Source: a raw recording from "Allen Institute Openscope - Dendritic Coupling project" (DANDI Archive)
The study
Layer 2/3 or layer 5 pyramidal neurons expressing GCaMP6f are imaged at two depths of visual cortex in awake, head-fixed mice free to run. Mice habituated to Gabor-patch sequences and natural movies later see violations of those patterns. The collection was made to test ideas about predictive coding.

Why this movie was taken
It is one recording of many, not chosen for its content, and may be uneventful. Female mouse 698808 (Rbp4-Cre;Camk2a-tTA;Ai93, 121 days old), lateromedial visual area, layer 5 neurons; brightening reports calcium rises with activity. Left: nominal depth 19 µm, aimed at apical dendrites. Right: 324 µm, aimed at cell bodies, recorded simultaneously. A bright cell can ghost at the same spot in the other panel. The clip runs 0 to 29.84 s, 143 frames about 0.21 s apart, each averaging 8 raw frames (38.1 Hz), so brief events are blurred. Four 0.3 s Gabor images then a 0.3 s blank repeat every 1.5 s throughout; surprise sequences at 7.9 to 12.1 s and 28.9 to 29.8 s. Recorded mean running speed is 0 throughout. Motion-corrected by the authors and lightly smoothed; contrast is fixed but separate for each panel. Scale not recorded; the picture may be rotated or mirrored.

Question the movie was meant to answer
How does activity in the apical dendrite and cell body planes behave during regular and pattern-violating sequences, and does coupling between them depend on how well visual input matches predictions?

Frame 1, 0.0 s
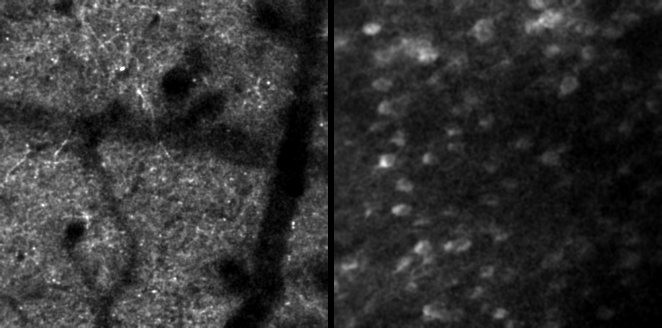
Layer 5 pyramidal neurons span the cortex: each cell body sits deep and sends an apical dendrite up to a branching tuft just beneath the pia. Somata receive largely basal, feedforward-weighted input, while tufts collect long-range feedback. Work in other preparations shows that back-propagating spikes combined with tuft input can trigger dendritic calcium spikes and burst firing. Predictive-coding models suggest this coupling could compare expectation with visual input, which is why regular Gabor sequences will be interrupted by surprising ones.

In the superficial plane, tuft branches and probably spines form a dense, speckled neuropil, with a few thin dendrites standing out. Unlabelled blood vessels cross it as dark, branching channels. In the deep plane, scattered somata appear, many with dimmer centres, as expected when GCaMP6f is kept out of the nucleus. Somata fade toward one side, which may reflect weaker illumination or vessel shadowing rather than quieter cells.

The mouse is stationary and the regular sequence is starting. A few somata are much brighter than their neighbours, consistent with sparse activity, but a single frame cannot separate high calcium from strong GCaMP6f expression. Nor can it link any tuft branch to its own soma.

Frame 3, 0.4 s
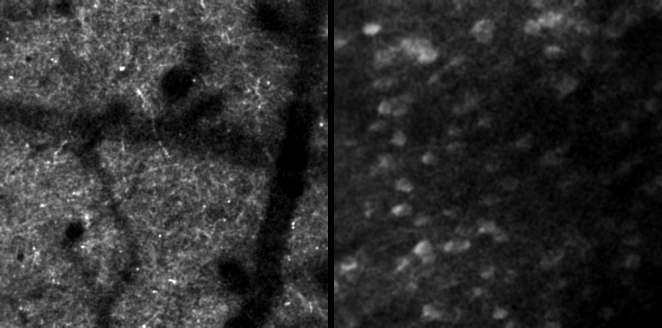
Individual layer 5 neurons are changing independently rather than the population responding as a block. One soma that was among the brightest in the deep plane loses most of its excess signal by 0.2 s and is at its resting level by 0.4 s. GCaMP6f falls over a few tenths of a second after brief firing, so this cell was probably finishing a calcium transient, not just expressing more indicator. In the same step a soma in the upper cluster flares, then drops back by 0.4 s, and a small group further along the plane brightens gradually through 0.4 s, possibly as those cells begin to fire. Most other cells hold nearly steady.

In the tuft plane, thin branches on one side fade and a long dendrite crossing a vessel becomes easier to follow. Local calcium changes could do this, but so could a slight shift in depth: a ring-like soma also blurs and dims. The mouse is still and the sequence is regular, so one cycle cannot separate visual responses from spontaneous firing, and no tuft–soma pairing is visible.

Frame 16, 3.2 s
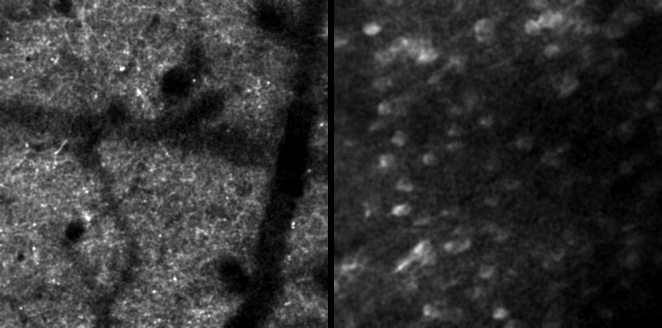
A single neurite in the deep plane produces the clearest calcium event so far. Beside one of the bright lower somata, where only a dim patch lay through 2.3 s, a straight, tapering process lights up by 2.7 s, peaks near 2.9 s and is already fading at 3.2 s. A fast rise with slower decay fits a short spike burst reported by GCaMP6f. The process outshines the soma it seems to join, perhaps because thin dendrites, with more membrane per volume, gain calcium quickly. It could equally be another cell's dendrite passing obliquely. No matching bright branch appears at the same spot in the tuft plane, so a ghost is unlikely.

One lower-edge soma flares briefly at about 1.1 s and recovers within two frames. The small soma group seen brightening at 0.4 s dims by 0.8 s and stays low, so its rise was brief. Most other somata hold steady.

Among tuft branches, the dendrite crossing the vessel fades early, with no comparable flare at 2.7 s. The neurite was dark one cycle earlier, so it does not fire at every repeat.

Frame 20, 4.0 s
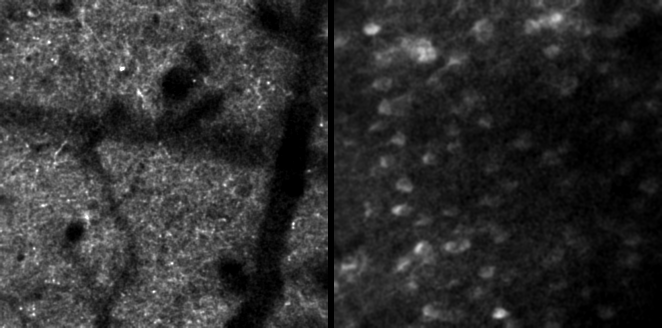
Two layer 5 somata fire in quick succession, probably each in a short burst. One near the edge of the deep plane jumps from modest brightness to the strongest signal in the field by 3.4 s, and a thin process beside it becomes faintly visible, perhaps its own dendrite filling with calcium. A second, far across the plane within a bright cluster, flares at 3.6 s. Both are clearing by 4.0 s but still hold over a third of their rise, as expected when spiking has stopped and the indicator signal is decaying. Their separation and staggered peaks suggest sparse, individual firing, although a shared visual drive with different delays remains possible. The earlier neurite keeps fading without re-firing.

In the tuft plane, a small spot below the horizontal vessel appears at 3.4 s and weakens by 4.0 s, possibly a spine or bouton with a local calcium rise. No tuft flare mirrors either soma, which argues against ghosting but does not exclude coupling: their tufts may lie outside this plane.

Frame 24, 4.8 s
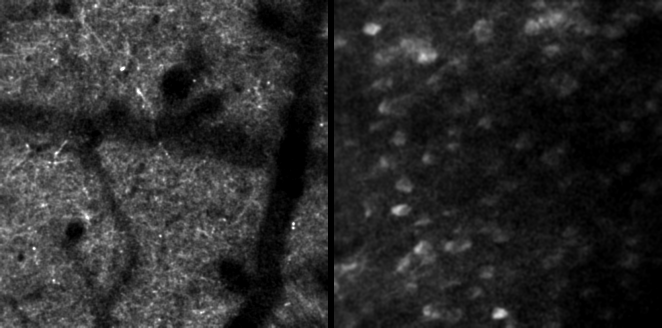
Deep somata keep exchanging brief calcium events while the apical tuft stays nearly constant. The edge cell that burst at 3.4 s has lost most of its signal by 4.6 s, then rises sharply at 4.8 s, so it is beginning a second burst about one stimulus sequence after the first. Two or three small cells stand out at 4.2 to 4.4 s and fade by 4.6 s, probably short spike groups of their own. A lower soma dips and brightens again alongside the edge cell's rise.

In the tuft plane, a small star-shaped set of processes near the large vertical vessel looks most distinct at 4.6 s, when one fine side branch briefly lights up, possibly through local calcium entry. The arbor as a whole changes little more than its usual frame-to-frame variation, and the thin dendrite crossing the horizontal vessel does not brighten with it, so neither a dendritic spike across the arbor nor a depth shift is established. The interval gives no clear evidence of tuft–soma coupling under the regular sequence.

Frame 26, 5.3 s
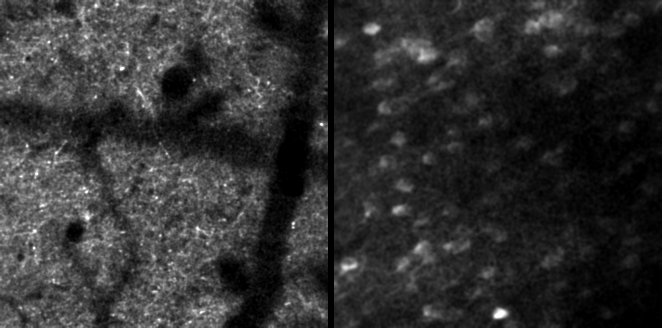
One deep-plane layer 5 soma is now probably firing its second burst. The edge cell that burst at 3.4 s jumps at 5.0 s to become the brightest soma in the field again and stays high at 5.3 s, so its rise at 4.8 s was the start of this event. The two bursts are about 1.6 s apart, close to the 1.5 s repeat of the Gabor sequence, so a visual drive at a particular point in the sequence is possible, though two events cannot show it. A soma at the side edge also brightens by 5.0 s and gains a little more by 5.3 s, while most neighbours hold steady. Two upper somata become clearer only at 5.3 s, when faint oblique processes also appear, so a small focus shift could explain those.

In the tuft plane, the star-shaped arbor dips at 5.0 s and returns at 5.3 s, within its usual range of variation, and the dendrite crossing the vessel changes no more than that. New spots and a short neurite appear elsewhere, possibly with local calcium entry. Nothing in the tuft follows the soma's jump closely enough to suggest that they belong to one neuron.

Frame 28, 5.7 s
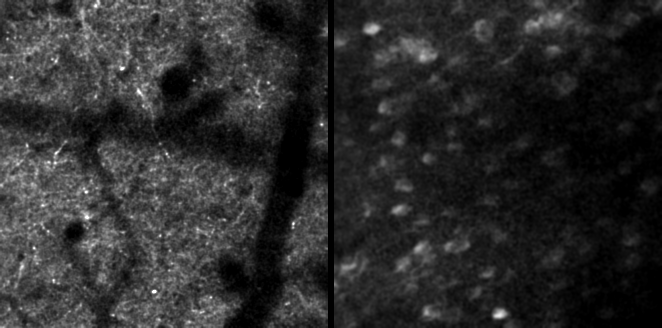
The layer 5 somata that led the last interval are now quieting, probably because their bursts have ended and calcium is being cleared. The brightest soma, at the lower edge of the deep plane, stays strong at 5.5 s and is clearly dimmer by 5.7 s. The cell at the side edge falls faster, to a faint, curved rim, although a slight loss of focus could exaggerate that drop. Most other somata hold, so this is not a population-wide decline. A short oblique neurite stands out among the upper cells at 5.7 s, either gaining calcium or entering the plane.

In the tuft plane, the dendrite approaching the horizontal vessel brightens at 5.5 s, and its thin course across the vessel is easier to trace by 5.7 s, while the star-shaped arbor weakens. A small spot far below grows over both steps, possibly a spine or bouton with local calcium entry. Other thin processes sharpen too, so depth movement remains plausible. The tuft changes accompany fading somata, but without traced connections they say little about coupling.

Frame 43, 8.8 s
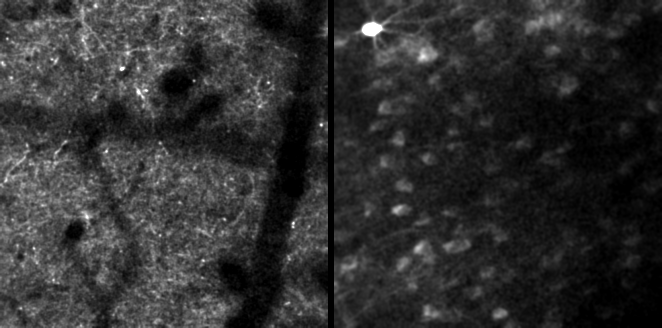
One deep layer 5 neuron now dominates, probably by firing two strong bursts. Near the upper edge, its soma is steady until 7.3 s, then saturates the display at 7.6 to 7.8 s as several radiating dendrites fill with signal. Back-propagating spikes probably open calcium channels along these branches. By 8.4 s the dendrites have faded while the soma stays bright, consistent with faster clearance from thin processes; by 8.8 s both flare again, indicating renewed firing. The first flare begins before the surprise run at 7.9 s, so it belongs to the regular sequence. The second falls within the run, but one cell re-bursting cannot show a violation response.

Earlier, the lower-edge cell fires a third burst at 6.5 s, about 1.5 s after its second, then declines; three events at the sequence period make a visual drive more plausible for this cell. A lower soma fires at 6.1 and again at 6.9 s. There is no population-wide surge.

In the tuft plane, short branches flare for a frame or two at 8.0 to 8.2 s, and a thin branch near the side edge becomes distinct at 8.8 s, alongside the second flare. Local calcium entry fits both, but no link to the bursting soma is visible.

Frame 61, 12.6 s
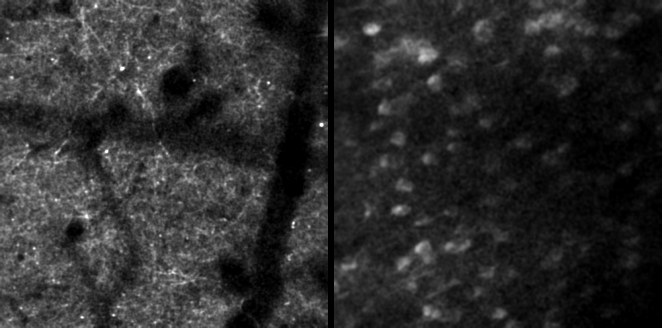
Several apical tuft branches now carry brief calcium events while the strongly bursting deep soma recovers. Its dendrites have largely faded by 9.5 s; the soma loses half its signal by about 9.7 s and four fifths by 10.7 s, as expected after a strong burst. A weak soma-shaped blob near the same position in the tuft plane at 9.0 to 9.4 s is a ghost, not tuft activity.

A forked group beside the large vessel and a separate short process flare at 10.1 s and are almost gone one frame later. A long, beaded branch, a second branch and scattered tuft spots then light together at 10.5 to 10.7 s, dip at 10.9 s and re-fire at 11.1 s before fading by 11.5 s. A short neurite in the deep plane follows the same double rise. It lies far from the branches' matching positions, so ghosting cannot explain this, and vessels and stable dendrites stay sharp. In recordings of this mouse on other days, some of the same branches again light with that neurite. One neuron's deep and tuft dendrites firing together is therefore likely, although its soma is not identified.

An upper-cluster soma fires at 11.8 s, and a neighbour stays brighter at 12.6 s as new fine tuft processes appear. The paired event falls within the surprise run, but the same pairing occurs elsewhere during regular sequences, so it does not require violation.

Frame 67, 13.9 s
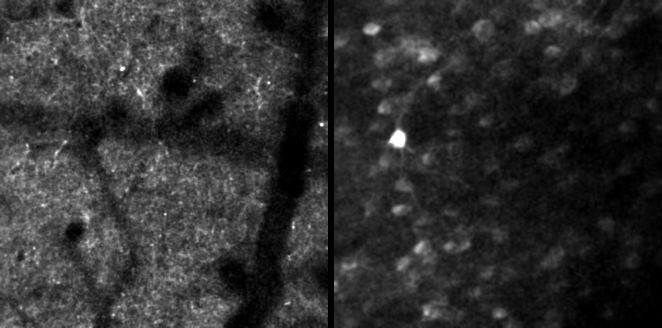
A layer 5 neuron in the deep plane fires twice, probably weakly and then in a strong burst. Its soma brightens by 13.0 s, peaks modestly at 13.2 s and is more than halfway back to its starting level at 13.7 s. At 13.9 s it saturates the display within one frame step, and thin dendrites radiating from it become visible for the first time. Most somata around it stay steady, so a focus shift cannot explain the jump. The branches are probably basal or oblique dendrites, lit as back-propagating spikes open their calcium channels; the smaller first event lit none clearly. A neighbouring soma flares separately at 13.7 s and dims by 13.9 s.

In the tuft plane, the short horizontal process fades early and no branch flares with the burst; a faint spot at the soma's own position is a ghost. Stable tuft structures lose contrast together around 13.7 s, so slight tissue movement could hide a weak event. In V1, about 40% of layer 5 somatic transients fade before reaching the tuft [PMC6974354], and this cell's tuft may also lie outside the plane. Regular sequences have resumed, so strong bursting does not require an ongoing violation.

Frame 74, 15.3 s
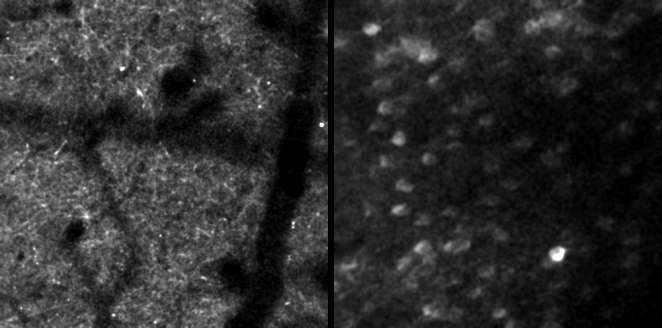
Strong firing passes from one layer 5 neuron to another, though nothing shows that the first drives the second. The cell that burst at 13.9 s keeps its dendrites lit through 14.1 s. They have mostly faded by 14.3 s while its soma still saturates the display, and the soma then dims to near its starting level by 15.3 s. It loses half its signal in about 0.6 s, much like the cell that re-burst at 8.8 s, although that cell's final tail was longer; display saturation hides the true peaks, so calcium loads cannot be compared closely.

A soma in the dim part of the deep plane brightens slightly at 14.7 s, forms a bright ring around its nucleus by 14.9 s and saturates at 15.1 s, when thin processes appear. Its stepwise rise suggests spiking accumulated over several tenths of a second. A nearby soma flares only around 14.7 s. Such strong signals here support the idea that this region's dimness is at least partly optical.

The tuft plane shows no matching large flare beyond faint ghosts at the two somas' own positions, so strong somatic firing again occurs without a visible tuft counterpart during regular sequences.

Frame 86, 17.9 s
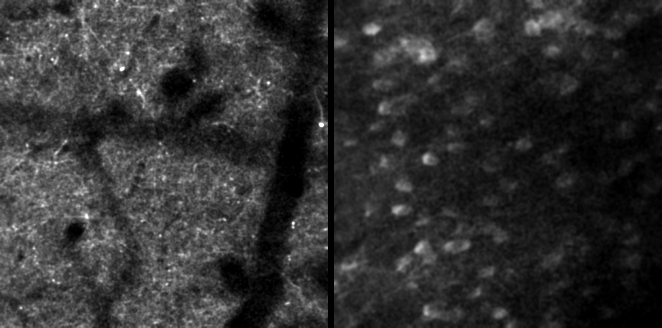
The strongly firing neuron in the dim region now stops bursting and clears its calcium. Its soma shrinks from display saturation at 15.3 s to a modest ring around the nucleus by 16.2 s and is close to its starting level by 17.0 s. Neighbours hold steady, so this is a real transient ending. The smooth fall without a second rise fits indicator decay and calcium removal after one burst, unlike the re-bursting cell at 8.8 s. Near the upper side of the deep plane another soma brightens only around 16.6 s, probably a short spike group, and a mid-plane soma brightens from about 17.5 s to a modest peak by 17.9 s.

In the tuft plane, a thin curved process joined to a persistent bright spot beside the large vessel appears at 17.9 s, with a short arc at the horizontal vessel, while the star-shaped arbor is slightly weaker than at 17.2 s. Local calcium entry is more likely than a depth shift, because the stable bright spots keep their contrast. The mid-plane soma is active at a similar time, yet nothing links it to either process, and the sequence remains regular.

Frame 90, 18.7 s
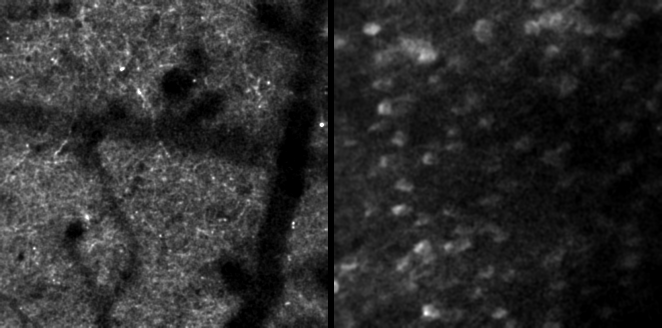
Several fine tuft processes reach their calcium peak and clear before a separate deep soma fires. The curved process beside the large vessel and the arc at the horizontal vessel are clearest at 18.1 s, when branches further along the large vessel also stand out. All fade sharply by 18.3 s and are essentially gone by 18.5 s. The spot attached to the curved process stays bright, nearby spots persist, and the star-shaped arbor is if anything stronger at 18.1 to 18.3 s, so the plane stayed in focus. Brief local calcium entry, possibly in branches of one arbor, is the better explanation.

In the deep plane, a soma near the side edge flares at 18.3 s and declines through 18.7 s, as after a short burst. The mid-plane soma that was active at 17.9 s falls back. Two somata, one at the lower edge and one at the side edge, brighten at 18.7 s. The tuft-then-soma order is suggestive, but no connection is visible.

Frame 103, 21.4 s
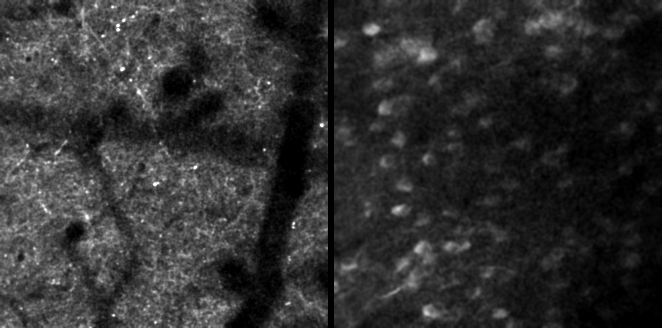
Layer 5 neurons fire in brief, staggered bursts, then activity appears in both planes almost together. The two somata that brightened at 18.7 s have dimmed by 19.1 s. Two mid-plane somata flare at 18.9 and 19.1 s and are mostly down by 19.5 s, as an upper-cluster soma peaks; this is the cell that fired at 3.6 s, and it is back near its starting level by 20.2 s. Their neighbours barely change, so these are probably separate short bursts.

By 21.4 s a tapering process lights up in the lower group, together with a faint cell body at its upper end, so that cell is its likely parent. It resembles the neurite of 2.7 s but lies below it and runs a different course, so it belongs to another dendrite.

In the tuft plane, a row of puncta, scattered spots and a short neurite also appear by 21.4 s. The row may be spines, or varicosities or boutons along one active process. The star-shaped arbor and several persistent spots change little, favouring local calcium entry over a simple depth shift. This near-coincidence fits coupling but shows no shared neuron, and the sequence is regular.

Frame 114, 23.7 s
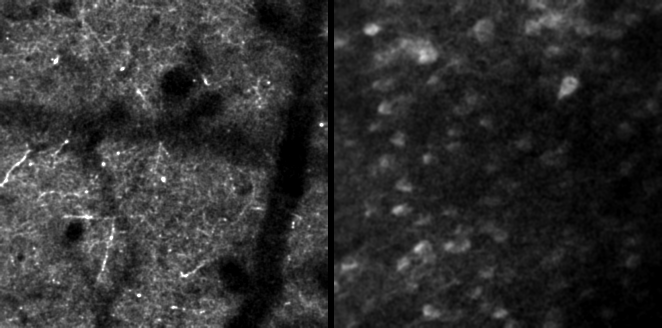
An apical arbor lights up across the tuft plane as a layer 5 soma fires. Tuft processes at the side edge, beside the small round vessel and near the lower end of the large vessel begin to brighten at 23.5 s and are strongest at 23.7 s. Vessels, persistent spots and stable dendrites keep their contrast, so calcium entry, through dendritic or back-propagating spikes, explains them better than a depth shift. Several of these branches also light together in another recording of this mouse, which suggests one wide tuft. In the same frame a soma in the dim deep region turns from a faint ring into a bright, tapered cell, probably through a burst. The tuft starts about one frame before the soma, and no branch can be traced to it, so the match may be chance; the sequence is regular.

Earlier, the deep neurite of 21.4 s peaks at 21.6 s and fades by 22.3 s, and a soma below the upper cluster flares at 21.6 to 21.8 s and decays by 23.3 s. Meanwhile groups of tuft puncta stay bright for a second or more, and a further row near the lower edge lights from about 22.1 s and persists. Such long-lasting puncta, unlike the brief branches, could be boutons on repeatedly firing axons, or spines.

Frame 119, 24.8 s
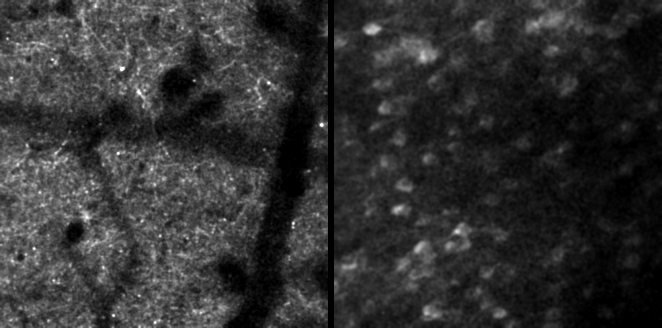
The bursting soma in the dim region and the tuft arbor that lit with it both clear their calcium within a few frames. The soma has lost half its excess signal by 24.0 s and is again a faint ring by about 24.4 s, while its neighbours hold, as expected after a short burst. In the tuft plane the branches have fallen to well under half by 24.0 s and are dark by 24.2 s; thin dendrites usually clear calcium faster than somata. The stable tuft structures do not change with them, so this is indicator decay, not the plane moving away. A short diagonal process shows only at 24.0 s, so the tuft activity did not end everywhere at once, and it need not all belong to one cell. The row of puncta near the lower edge fades more slowly, through about 24.6 s.

At 24.8 s a different soma flares within one frame step, just beside a ring-shaped cell in the lower group. It probably begins its own burst; no comparable tuft flare accompanies it, and the sequence remains regular.

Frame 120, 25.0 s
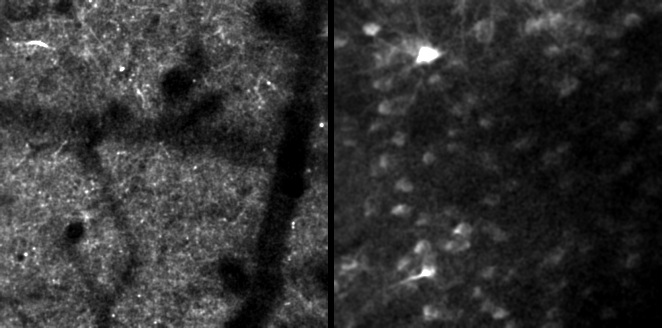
Two layer 5 neurons burst within the same frame step, and one tuft branch lights up with them. In the upper cluster, the soma that fired at 11.8 s goes from modest signal at 24.8 s to display saturation at 25.0 s, and faint dendrites fan out from it, probably filled with calcium by back-propagating spikes. In the lower group, a dim cell brightens strongly together with a tapering process continuous with it, so cell and process are probably one neuron. It lies beside the neurites of 2.7 and 21.4 s but is a different cell from the one lit at 21.4 s. The soma that flared at 24.8 s gains only slightly more.

In the tuft plane, a short curved branch near the side edge becomes very bright while the star-shaped arbor and persistent spots change little, so local calcium entry is likely. Nothing at the matching spot below suggests a ghost. Slight blurring in both planes hints at a small movement, but too little for these jumps. The timing fits soma–tuft coupling, yet this branch cannot be assigned to either cell, and the sequence is regular.

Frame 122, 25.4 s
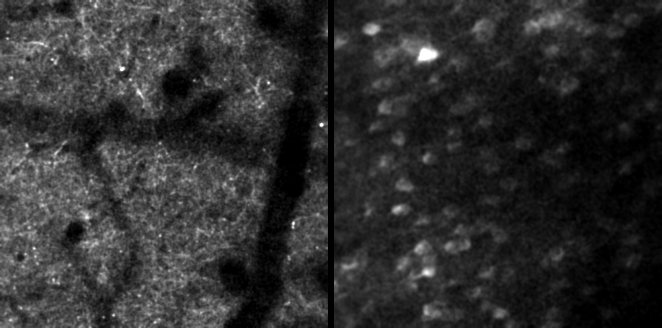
The two layer 5 neurons that burst together are now recovering at different rates. In the lower cell, soma and tapering process stay strong at 25.2 s. By 25.4 s the process has lost most of its signal while the soma keeps about two thirds, as expected if thin branches, with more membrane per volume, clear calcium faster. Their shared rise still supports one neuron. The upper soma still saturates the display, while its fanned dendrites fade by 25.2 s and are almost lost by 25.4 s, the same pattern. The soma that flared at 24.8 s has largely faded by 25.2 s, so its event was short.

The curved tuft branch weakens at 25.2 s and is only a faint line by 25.4 s. Its timing resembles the lower neuron's, but rapid dendritic clearance would also fit the upper cell, so its parent remains unknown. The star-shaped arbor dims and then sharpens as stable tuft spots lose and regain contrast, so a brief small movement may steepen these falls. The sequence remains regular.

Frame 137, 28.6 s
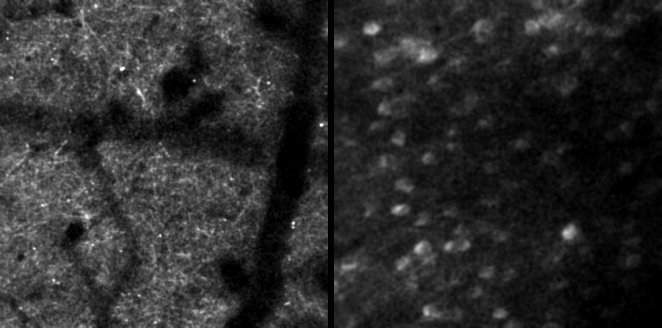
Three layer 5 neurons probably fire short bursts together at 26.9 s: a mid-plane ring-shaped soma, another deeper in the dim region and one near the side edge all brighten while their neighbours hold steady, and all are near baseline by 27.5 s. Shared input could align them, but so could chance, since a few cells also coincided at 3.4 to 3.6 s. Of the two neurons that burst at 25.0 s, the lower has cleared by 26.1 s, while the upper keeps about a third of its excess until nearly 27 s, probably through some further spiking. A thin oblique process in the lower group flares twice, at 26.5 and 27.1 s.

In the tuft plane, the row of puncta near the lower edge that was bright from 22.1 to 24.6 s lights again by 26.9 s, persists at 27.5 s and has faded by about 28.3 s. The stable star-shaped arbor favours local calcium entry along one process, possibly at spines, varicosities or boutons. The puncta outlast the somatic flares, so coupling is possible but unproven.

By 28.2 s another soma in the dim region starts to rise; it peaks near 28.4 s and is already declining at 28.6 s. Its burst precedes the surprise sequence, so a violation cannot have triggered it.

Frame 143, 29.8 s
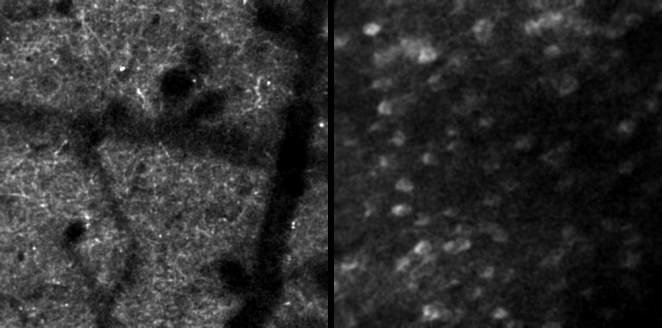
The layer 5 soma in the dim region has stopped firing and clears its calcium as the surprise sequence begins. It is already much dimmer by 28.8 s and a faint patch by 29.4 s while its neighbours hold, so its short burst belongs to the regular sequence. No population-wide surge follows. One soma on the opposite side of the plane brightens modestly at 29.6 s, and another near the side edge stands out at 29.8 s, possibly each after a few spikes.

In the tuft plane, the star-shaped arbor strengthens slightly at 29.8 s, within its usual variation, as fine branches sharpen near the side edge and above the horizontal vessel. Local calcium entry during the surprise would fit, but the change is too small to separate from noise or slight movement. The clip ends before this sequence finishes. With one earlier surprise run, part of this sequence and no soma traced to its tuft, it shows sparse bursts and brief tuft events, but cannot test whether prediction alters their coupling.

